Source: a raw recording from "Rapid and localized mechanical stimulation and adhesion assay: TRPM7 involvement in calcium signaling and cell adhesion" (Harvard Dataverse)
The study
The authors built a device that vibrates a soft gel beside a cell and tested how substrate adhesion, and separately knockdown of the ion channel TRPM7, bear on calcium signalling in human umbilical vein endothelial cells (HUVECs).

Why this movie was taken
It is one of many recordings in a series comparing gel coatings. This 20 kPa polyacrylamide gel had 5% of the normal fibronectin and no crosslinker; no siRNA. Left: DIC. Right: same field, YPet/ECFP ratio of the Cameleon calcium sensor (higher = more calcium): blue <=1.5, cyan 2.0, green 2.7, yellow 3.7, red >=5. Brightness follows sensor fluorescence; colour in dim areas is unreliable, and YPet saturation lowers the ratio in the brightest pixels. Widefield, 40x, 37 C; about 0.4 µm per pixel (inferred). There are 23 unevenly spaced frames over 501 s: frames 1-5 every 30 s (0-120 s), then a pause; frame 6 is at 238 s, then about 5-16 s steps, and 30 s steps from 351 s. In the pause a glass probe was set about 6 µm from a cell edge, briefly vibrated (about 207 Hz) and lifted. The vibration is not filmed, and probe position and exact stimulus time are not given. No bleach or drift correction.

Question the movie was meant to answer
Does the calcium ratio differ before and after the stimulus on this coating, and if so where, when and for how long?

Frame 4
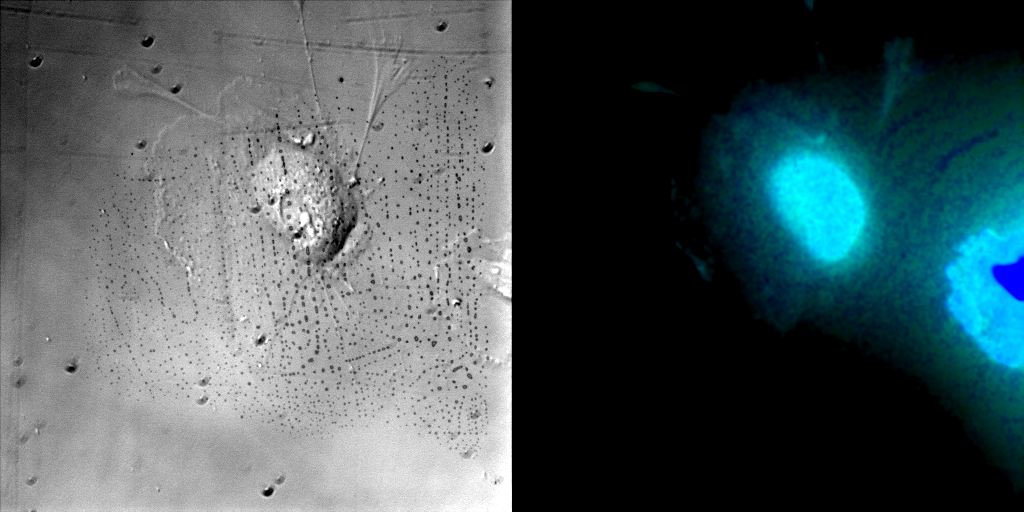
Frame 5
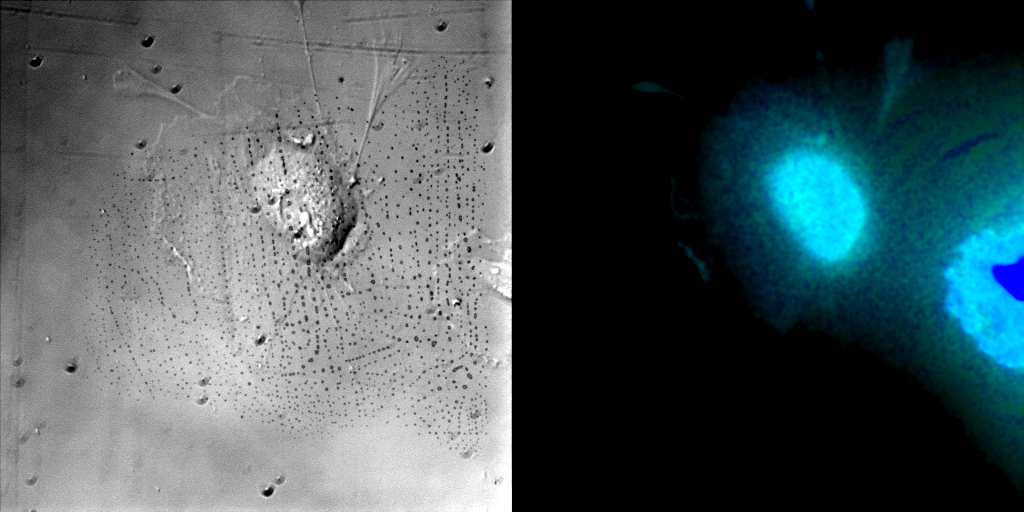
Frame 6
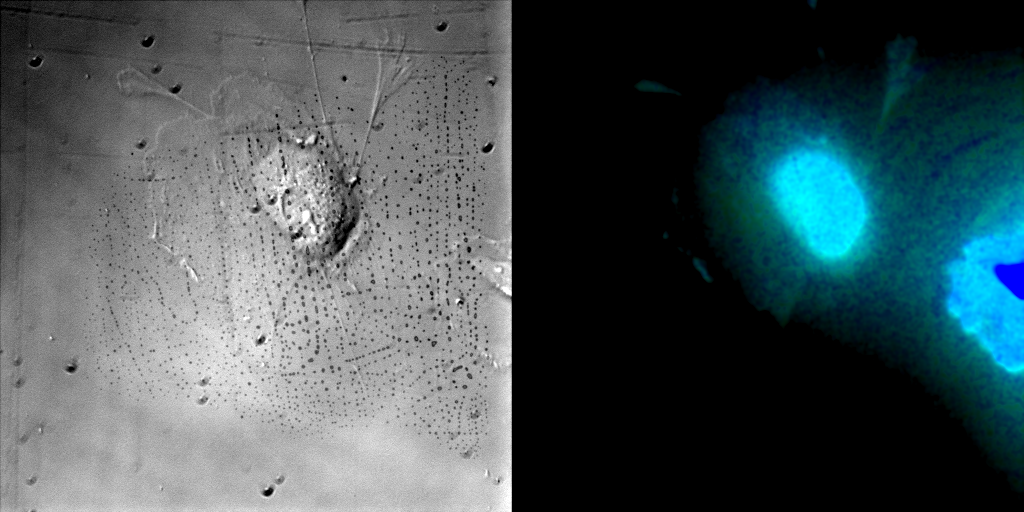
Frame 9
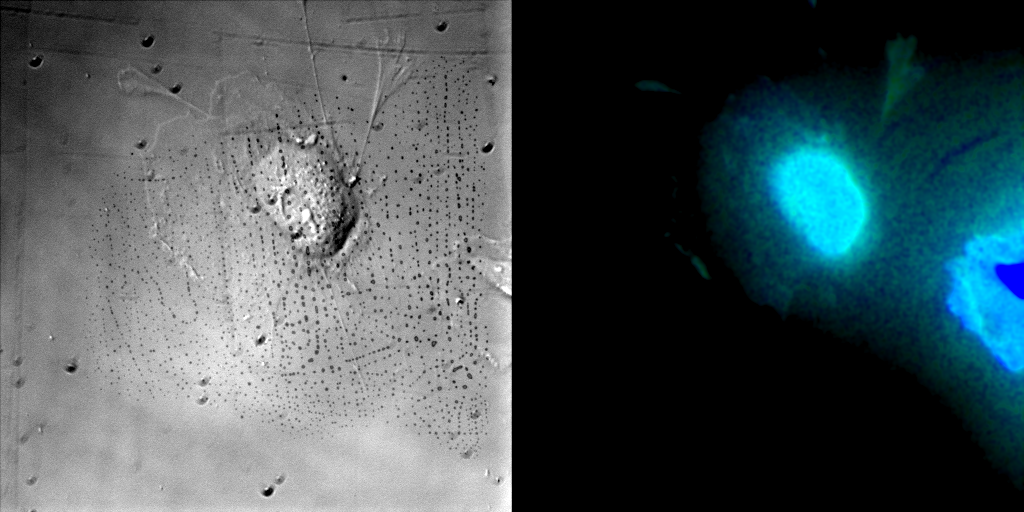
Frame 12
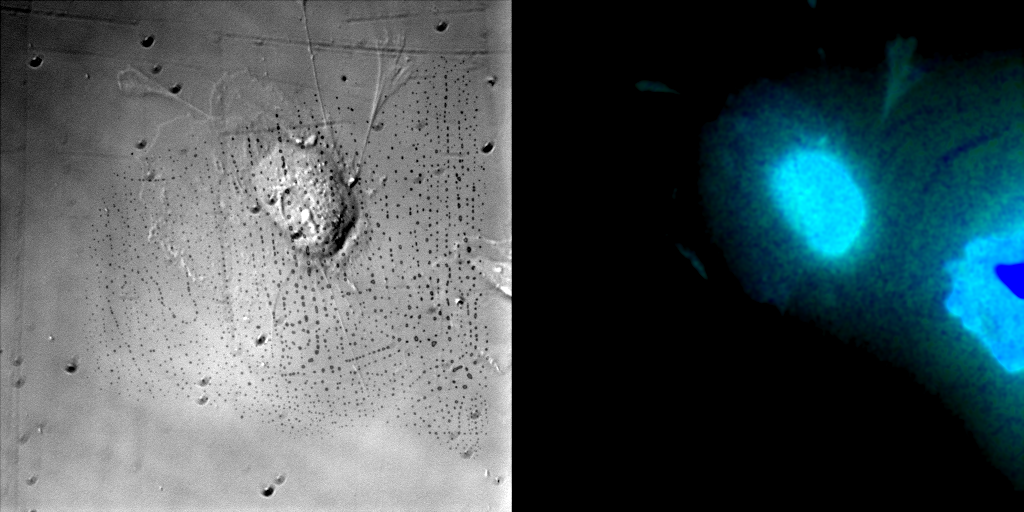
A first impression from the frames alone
Calcium rise confined to the thin lamella while the thick body stays flat. Seen: at the first point after the pause the Cameleon ratio is raised in one broad lamellar patch (about 2.1-2.2 against 1.85 before). It stays up for one more point and then decays in place, while the body, upper lamella and neighbour do not follow. Known: on well-coated gels this stimulus usually gives entry through stretch-activated channels followed by wider store release. Inference: sparse fibronectin may have uncoupled local entry from store amplification, or a small entry may be diluted in the tall body. The onset was not filmed, so this could be the tail of a larger event or a spontaneous local event. A whole-cell average would score this cell as a non-responder.

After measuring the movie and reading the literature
Small local calcium rise after gel vibration
In the first images after the gel was vibrated, one edge of a weakly attached blood-vessel cell showed a small calcium rise lasting about 20 seconds while the cell body stayed flat, seen in 2 of 4 such cells and already described by the authors as the usual kind of response, although one of those two cells also had a local rise before the vibration.

First, what could not be tested. The file holds no raw channels, no probe position, no images of the stimulus and no unstimulated control, so cause and mechanism remain inference.

What is seen, in one cell: after two steady minutes and a pause for the vibration, the lamella at the left and the lower tip had a raised ratio. The patch read 1.88 before and 2.09, 2.12, 2.01, 1.91 at 238, 243, 251, 258 s, about ten baseline standard deviations at peak. It grew, then vanished almost in place. Body and upper lamella stayed flat. Colour display and smoothing of the raw data could change its size; they are unlikely to create a patch that other dim regions lack. Against this, the neighbour and top right dropped 2-3% in the same frames, brightness in the patch fell, and channels rebuilt from the display move in opposite directions only when compared with later frames.

It is not simply thin against thick, since the upper lamella is flat. Two further sites followed: a fragment outside the margin, peaking at 251 s, and a distant thin process, lit from base to tip between 243 and 258 s. These were clear in this movie only.

Of four low-fibronectin movies, two show a local patch at the first frame after the stimulus and two do not. One of 20 baseline frames also shows one: the repeating cell had a larger local rise before its stimulus and others later. The counts favour a response to vibration but do not settle it. One fully coated cell rose throughout; one uncoated cell drifted slowly.

I hold a weak local response to vibration at about 60%, a spontaneous event at 25%. Traction-driven Piezo1 flickers are a precedent for the latter. Uncoupling by sparse fibronectin is not supported: on fully coated gel the same laboratory scored 20% of control cells as local, and blocking stores made most responses local.

The core is in the source paper, which calls a transient rise near the probe usual, scores a small region there, and reports weaker mean responses on low fibronectin. What remains is small: delayed secondary sites in one cell and a pre-stimulus rise in another, neither found in the passages read. Imaging through the stimulus, unstimulated cells and an ATP scavenger would decide.

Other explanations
1. Spontaneous local event, about 25%. For: FN C7, 1 pre-stimulus event and recurrences at 240-250, 280-290 s. Against: none in this cell's 5 baseline frames, but sampling every 30 s misses events this short.
2. Tail of a larger response in the unfilmed pause, about 10%. For: onset unseen. Against: area and ratio still growing between 238 and 243 s, body at baseline.
3. Display or imaging artefact, about 5%. For: frames 6-7 carry a 2-3% field change elsewhere, and brightness falls in the patch. Against: that change has the opposite sign, other dim regions are flat, secondary sites peak at other frames, DIC shift is zero.
Thin against thick: the upper lamella is flat too, so thinness alone does not set the limit. Dilution in the tall body may shape the inward gradient; not separable here. Bright, display-saturated regions can report calcium (+30-65% in the full-fibronectin movie), but less than dimmer ones (+82-99%), so the body could hide a small rise.
Sparse fibronectin uncoupling stores: untested, and local responses also occur on fully coated gel.

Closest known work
PMC4422584 (opened, passages): the nearest; same data, local transient near the probe stated as usual. Left as new: only the delayed secondary sites (1 cell) and the pre-stimulus local rise (1 cell), neither seen in passages read.
PMC3203865 (opened, passages): same laboratory, 2011, HUVECs on fully coated gel, about 140 Hz vibration; 80% global, 20% local in controls; mainly local with thapsigargin, U73122, gadolinium or ML-7. Same sensor type and local class of response. Differs: full coating, probe 25 µm deep in the gel.
PMC6685976 (opened, passages): Piezo1 flickers driven by cell traction without outside force, more often at the periphery. Same: unstimulated peripheral events, as in FN C7. Differs: TIRF; other cell types in passages read.
PMC4393204 (abstract only): focal suction raises calcium under the pipette in HT1080 cells via TRPV2, and it spreads through the cell.

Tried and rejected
- Dimness or background as sole cause: unlikely, other dim regions flat.
- Stage drift: DIC shift zero in all frames.
- Finding the probe in DIC: failed, only broad illumination and cell-edge changes.
- Body blind through saturation: not fully rejected; bright regions respond but less.
- Opposite changes in the two channels: raw test impossible; rebuilt channels support it only relative to frame 12.
- Small excursions at the body edge (frames 13, 19): co-vary with lower-right cytoplasm, not counted.
- Retraction tied to the patch: the margin at 105° was 137-139 px before, 130 at 238 s, 121 at 258 s, 103 at 501 s, but the left margin with a similar rise did not retract.
- Event counts: 1 of 20 baseline against 2 of 4 first post-stimulus low-fibronectin frames; post hoc, frames not independent, not decisive.
- Threshold detector in the uncoated movie is swamped by its slow drift, up to 1062 µm² late.

